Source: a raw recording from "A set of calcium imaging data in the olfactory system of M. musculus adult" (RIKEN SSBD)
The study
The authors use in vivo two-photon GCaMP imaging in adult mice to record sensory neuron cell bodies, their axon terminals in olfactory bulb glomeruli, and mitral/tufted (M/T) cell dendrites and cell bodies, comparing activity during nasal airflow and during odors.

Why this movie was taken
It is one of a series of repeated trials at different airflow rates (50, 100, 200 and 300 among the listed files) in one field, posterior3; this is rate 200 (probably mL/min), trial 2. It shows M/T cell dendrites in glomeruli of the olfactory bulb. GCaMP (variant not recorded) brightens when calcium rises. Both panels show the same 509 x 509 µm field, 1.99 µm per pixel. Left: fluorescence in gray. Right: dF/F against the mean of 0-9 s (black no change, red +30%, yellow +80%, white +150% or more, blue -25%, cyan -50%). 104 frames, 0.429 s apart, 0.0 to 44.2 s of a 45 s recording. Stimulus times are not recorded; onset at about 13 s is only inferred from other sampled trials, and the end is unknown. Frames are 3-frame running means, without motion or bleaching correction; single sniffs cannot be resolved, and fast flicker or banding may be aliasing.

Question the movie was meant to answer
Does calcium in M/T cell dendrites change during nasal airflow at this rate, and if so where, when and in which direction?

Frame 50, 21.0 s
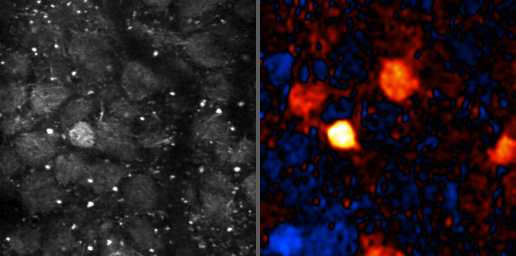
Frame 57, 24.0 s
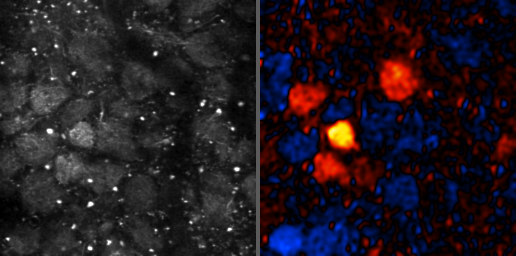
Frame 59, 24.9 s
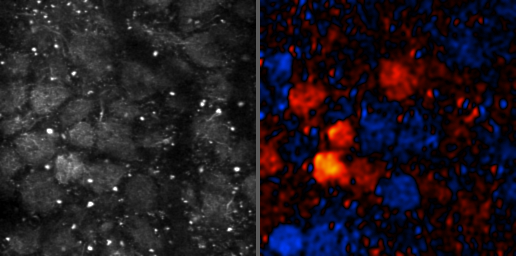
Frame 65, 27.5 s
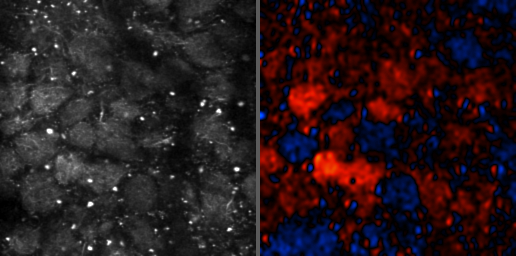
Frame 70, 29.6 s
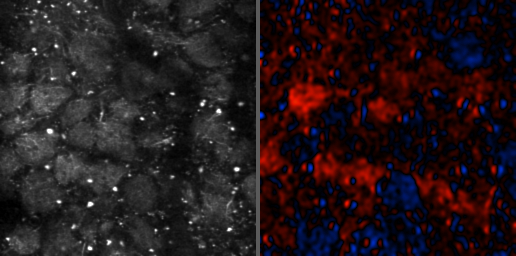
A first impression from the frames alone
A neighbouring pair switches on as the remaining airflow responses collapse. Seen: the stronger member rises from near baseline at 23.2 s to about 31% at 24.0 s and 54% at 24.9 s as the small, rounded, far-side edge and lower-edge glomeruli fall. The notes report the rise at 23.3-23.7 s in all six trials examined, including a rate-50 trial where the small one had already faded. Known: off responses to odor occur in juxtaglomerular neurons [PMC3578271]. Inference: an airflow-off response, release from inhibition by cells other than the small glomerulus, or receptor neurons sensitive to flow cessation or the return of nasal odorants.

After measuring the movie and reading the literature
One bulb glomerulus lights when airflow apparently stops
In the mouse smell centre, one cluster of nerve-cell dendrites hardly answers air flowing through the nose but brightens strongly about ten seconds later, when the airflow apparently stops, in all six recordings checked from one field.

The decisive tests (varied airflow duration, a valve record, scrubbed air, terminal imaging) cannot be run here, so the cause is untested.

Most glomeruli brighten when nasal airflow apparently starts at about 13 s, then decline. One, A, hardly responds then but rises at 23.8-24.2 s in 6 of 6 movies, by 35-90% of baseline, z 12-28 against quiet windows. Among 21 regions measured, only A and a region cut by the left edge of the frame have a late rise larger than their onset response in every movie.

The first reader's 'pair' is too broad. Neighbour B responds more at onset than later in 6 of 6 movies, and its late rise is clear (z above 4) in 3 of 6. It is not simply light from A, as the signal extends further toward B than in other directions.

'As the remaining responses collapse' holds at rates 200 and 300, where four or five glomeruli fall, and for two at rate 100. At rate 50 none falls, though A rises most; the upper-left glomerulus stays up in all six. This argues against release by the strong small neighbour, but rests on one movie.

I infer at about 80% that the airflow ends near 23.5 s. At higher rates a flicker repeated almost identically across the 200 trials, hence tied to the apparatus, stops then. A fixed ten-second delay remains possible. Why A responds is open. A is not below baseline during flow, which counts against rebound; the left-edge region is, which favours it there; one lower-left region remains suppressed after the event at 200-300, so release is not general. Returning odorant or resumed breathing could also act, and the broad late rise at rate 50 (8 of 21 regions) fits that.

Could processing have made it? The signal is in raw gray fluorescence, so the dF/F baseline did not create it. The three-frame mean blurs timing by about 0.4 s and cannot create a rise lasting seconds. Drift was tested and is negligible. Single-plane imaging leaves axial motion unmeasured, but the ring stays flat. Slow scanning can alias the flicker, so its frequency means nothing.

Nearest opened paper: PMC13066794, odor-OFF responses in M/T glomerular dendrites in a constant air stream. What is left is an apparent OFF response to airflow itself, in one field. The probable source paper was unreadable and its Figure 1E may already show it.

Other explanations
1. Fixed ~10 s delayed ON response, or a second valve event: about 15%. For: same time in 6 of 6. Against: coincides with the falls at 200-300 and the end of the apparatus-locked flicker. Not excluded.
2. Release by the small neighbour alone: about 5%. For: falls at the same time in 5 of 6. Against: rate 50, 1 of 6.
3. Release by collapse of ON activity generally: about 10%. Against: rate 50, 0 of 21 regions fall while A rises 90%. At rate 100 two regions still fall, so that movie does not speak against it.
4. Release or rebound from inhibition lasting as long as the flow: plausible. For: the lower-left glomerulus stays suppressed until then and recovers at all rates; left edge as above. Against: A not suppressed; another suppressed region (65,235) is still -17 to -23% after the event at 200-300, so release is not general.
5. Ambient odorant returning after flow, contaminated air, resumed breathing, or pressure transient at valve closure: about 25%. No call tests it. At rate 50 the late rise is broad (8 of 21 regions), which fits a general event better than one selective to A.
6. Processing artefact: about 1% for A's rise (see full report).
7. Spill from A as the whole of B's rise: about 10%.

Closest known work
PMC13066794 (opened): nearest. Same: two-photon GCaMP6f of M/T dendrites in mouse glomeruli, distinct sets responding after stimulus offset, release of odor-evoked inhibition proposed. Differs: odor injected into a constant room-air stream, awake mice. Left as new: the stimulus that ends here is nasal airflow rather than odor in a constant stream.
PMC3578271 (opened): OFF in 3% of tabulated responses of juxtaglomerular neurons and 2% of 91 responding glomerular regions; latency moved with odor duration; some inhibited neurons rebounded. Differs: odor, dye-stained neuropil, not M/T dendrites.
PMC3027679 (opened): deodorized airflow ON versus OFF in double-cannulated rats changed 12 of 45 mitral cells; passages read do not describe excitation at flow end.
PMC6397952 (opened): M/T cells responding to odor concentration decrements or increments.
PMC8059884 (opened): suppressive M/T calcium signals nearly always matched by glutamate suppression, making a presynaptic origin credible; does not address airflow offset.
PMC8691435 (abstract only): clean-air pulses give glomerular codes for stimulus dynamics in honey bee; offset not checked.

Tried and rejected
Drift and ring tests: neither explains A. Systematic count of 21 hand-placed regions with a quiet-window null: the pair claim narrowed, collapse claim narrowed. Spill test toward B: spill alone disfavoured. Release by the small neighbour: disfavoured by 1 movie only. Suppression of A during flow: not seen. My earlier statement that most ON activity had gone at rate 100 was wrong (small glomerulus still 83%) and is withdrawn; so is the statement that every active glomerulus collapses (upper-left does not). Late risers (178,190) and (121,110) are not clean OFF responders: the first passes in 5 of 6 but stays raised to the end, the second passes in 2 of 6. Automatic first-crossing frames were noisy and not used. Airflow-offset searches found none in mouse bulb.

